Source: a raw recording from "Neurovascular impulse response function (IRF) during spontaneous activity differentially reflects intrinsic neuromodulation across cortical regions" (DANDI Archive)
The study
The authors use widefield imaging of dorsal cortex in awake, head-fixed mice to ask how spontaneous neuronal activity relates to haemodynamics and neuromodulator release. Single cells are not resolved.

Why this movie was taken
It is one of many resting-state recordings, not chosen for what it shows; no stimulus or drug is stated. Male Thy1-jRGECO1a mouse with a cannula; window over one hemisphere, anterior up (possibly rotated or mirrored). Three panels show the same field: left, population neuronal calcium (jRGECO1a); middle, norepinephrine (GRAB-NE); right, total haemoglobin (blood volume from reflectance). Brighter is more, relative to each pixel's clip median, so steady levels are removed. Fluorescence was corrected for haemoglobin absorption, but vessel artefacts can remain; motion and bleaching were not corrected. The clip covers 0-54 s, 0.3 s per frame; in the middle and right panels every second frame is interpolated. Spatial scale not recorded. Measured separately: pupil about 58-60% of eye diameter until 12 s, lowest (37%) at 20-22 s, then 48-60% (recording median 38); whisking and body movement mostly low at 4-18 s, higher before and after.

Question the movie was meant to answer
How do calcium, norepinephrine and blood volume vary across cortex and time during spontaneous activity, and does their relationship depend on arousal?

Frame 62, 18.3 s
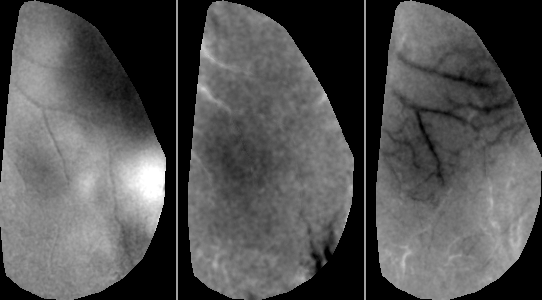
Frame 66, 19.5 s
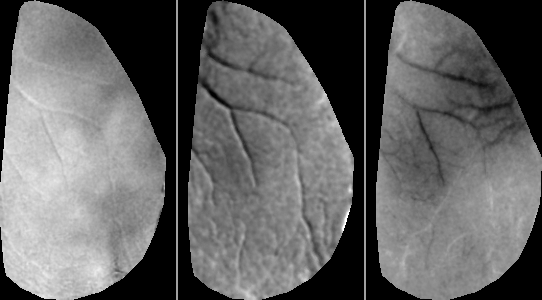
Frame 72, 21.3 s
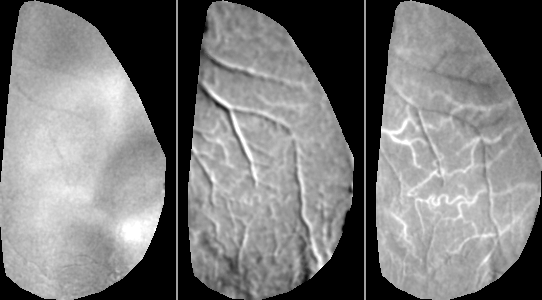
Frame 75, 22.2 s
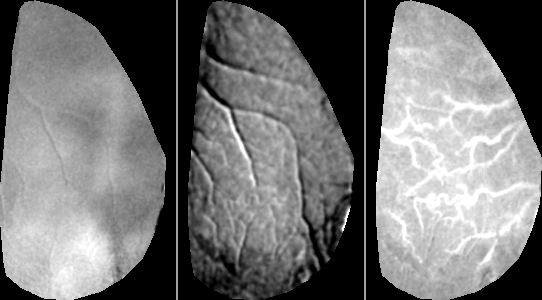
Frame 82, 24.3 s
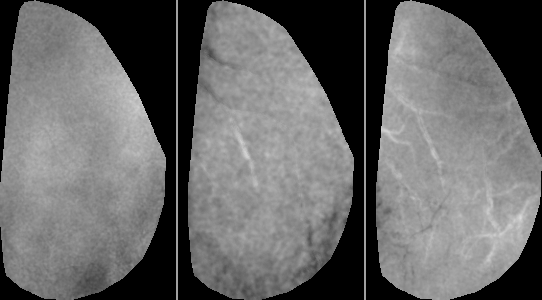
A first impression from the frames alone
Anterolateral arterioles lose their extra blood while local neurons keep firing. Haemoglobin peaks at about 22.2 s, and anterolateral branches are back to background by 24.0-24.3 s. Calcium passes to anterolateral cortex at 23.7-24.0 s and is still mildly raised at 24.3 s. Elsewhere in the clip arterioles follow local firing about a second later, so this is a mismatch in time and place. It falls as the pupil rewidens after its minimum. A constricting arousal signal such as norepinephrine could override local coupling. Alternatives are the natural end of a large dilation, pressure or flow redistribution, or weak firing that drives little dilation. GRAB-NE cannot decide, because it changes in the direction expected of residual haemoglobin absorption.

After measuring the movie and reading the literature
Blood volume falls cortex-wide, not only in front
In one event in one mouse, all 8 front-side patches lost their extra blood while calcium stayed raised, but blood volume fell in 55 of 57 patches of the window at that time and the front-side difference is about what its own earlier calcium predicts.

First, what went against this reading or could not be tested. Calcium alone, fitted without the event, over-predicts anterolateral blood volume by about 6 uM at 24.0-25.2 s, against 3 uM elsewhere. Relative to the rest of the field, 6 of 8 anterolateral blocks are low at 23.4-24.0 s, against 6 of 49 others. The match between blood and calcium patterns is inverted at 24.6 s, and at a 1.2 s lag reaches its clip minimum at 25.8 s. Adrenergic blockade and averaging over full recordings could not be done, so the cause is untested.

The reader's observation is real. Arterioles over the front-lateral window lost their extra blood between 22.2 and 24.3 s while calcium stayed 3-7% above its clip median; all 8 anterolateral blocks show it.

It is not confined there. Blood volume fell by more than 1 uM in 55 of 57 blocks, and 35 of 49 other blocks also ended near baseline with calcium above 2%, although a stricter calcium criterion flags only 17 of 57. The front fell about a second before the back. That head start has an ordinary account: anterolateral calcium was below the field at 22.2-22.8 s and its blood volume already lower at 18-21 s. Predicting the anterolateral-minus-rest difference in blood from the same difference in calcium leaves -0.5 and -0.4 uM at 23.4 and 24.0 s, exceeded by 44% of other frames. So most of the finding is a shared fall, and no local override is needed.

What drives the shared fall is open. Norepinephrine signal rises beforehand and aids anterolateral prediction but not the rest of the field; it carries haemoglobin structure in 5 of 5 sensor movies, the mutant control included. Drift removes half the anterolateral shortfall and saturation a little. Generic mismatches occur in 5 of 5 calcium movies but exceed shuffled levels in 0 of 5; in this clip the commonest time is 3.0 s, without pupil change.

Processing: subtracting each pixel's clip median sets 'baseline' relative to a 54 s excerpt with a deep trough, which biases the kernels. Haemoglobin has 0.6 s steps, so one-second lags are coarse. Neither makes the fall, seen on consecutive real frames in vessels and tissue. Residual absorption in calcium was not measured; the late calcium patch has no vessel pattern.

The record's abstract already reports calcium-kernel failure at high arousal. The nearest paper opened, PMC4922613, describes pupil-linked global haemodynamics over local responses. Only a weak regional timing hint, from one event, remains new.

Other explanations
1. Noradrenergic constriction as the cause of the shared fall (about 30%; compatible with the above). For: global GRAB rises from -0.7 to +1.7% between 18.6 and 21.0 s, before the haemoglobin peak, and again at 24.0 s; GRAB lifts median CV R2 from 0.04 to 0.30, and in AL from -0.32 to 0.35, above every shifted-GRAB surrogate. Against: in the rest of the field averaged, GRAB worsens R2 (-0.31 to -0.71; 25% of shifts do as well) and leaves the shortfall. Fine-scale GRAB follows haemoglobin at +0.4 to +0.6 %/uM in 5/5 sensor movies, mutant included, and its frame-to-frame global slope is negative in 5/5, so it is contaminated. Residual against pupil change: 0.26, 0.28, 0.00, 0.02, 0.38.
2. AL-specific override of coupling (about 8%): see the tests against, above; weakened by the relative-calcium fit.
3. Slow drift or deep trough biasing the kernel (contributor, about 50%): drift halves the AL residual (-6.05 to -3.03) and cuts the rest from -3.11 to -1.15 uM.
4. Saturating dilation (contributor, about 30%): AL at 24.0 s -6.4 to -5.3, rest at 24.6 s -5.0 to -3.8.
5. Flow redistribution: posterolateral haemoglobin stays above prediction (8/57 blocks above zero). Pressure was not measured; 10%.
6. Display, interpolation or motion artefact as the whole cause: 3%.

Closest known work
Nearest paper opened: PMC4922613 (passages): awake mouse visual cortex haemodynamics are local plus large global components, the global one correlated with pupil, a noradrenergic contribution suggested. Same: a shared swing over a local response. Differs: visual stimuli, no calcium or NE imaging.
Record of dandiset 001543 (opened, a check, abstract only): same dataset, IRF failure at high arousal and repair by NE. Differs: population result, no single event.
PMC9941497 (opened): arteriole constriction at microarousals and awakening. Differs: sleep, two-photon; no sleep scoring here.
PMC7758068 (opened): large sleep dilations, rapid constriction on waking. Differs likewise.
PMC10923894 (opened): noradrenergic and serotonergic effects on evoked hyperaemia; discusses NE constriction redistributing flow. Differs: sensory-evoked.
PMC10592480 (opened): low arousal raises neural fluctuations mainly in anterior lateral frontal cortex. Differs: no such mismatch in the passages read.
Left as new: only a possible regional timing difference in one event.

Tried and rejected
Kernels from rec_16137851 and rec_16137853 (same mouse) fit the main clip poorly (r -0.12 to 0.45), so the near-zero to -1.7 uM AL residuals they give are not a fair test. An earlier z-score that included the event in its spread made AL look weaker than medial cortex (-1.7 to -1.9 against -2.3 to -2.8); with the event held out AL is the larger, so that argument is withdrawn. A +0.67 correlation of the 24.6-26.4 s haemoglobin change with the 23.7-24.9 s calcium map comes 1.5-2.7 s late, where the typical value is +0.26 to -0.37, so it suggests unusually slow or persistent rather than plainly normal coupling. Calcium-only kernels often have negative CV R2, so significance is weak. First event script failed, rerun.

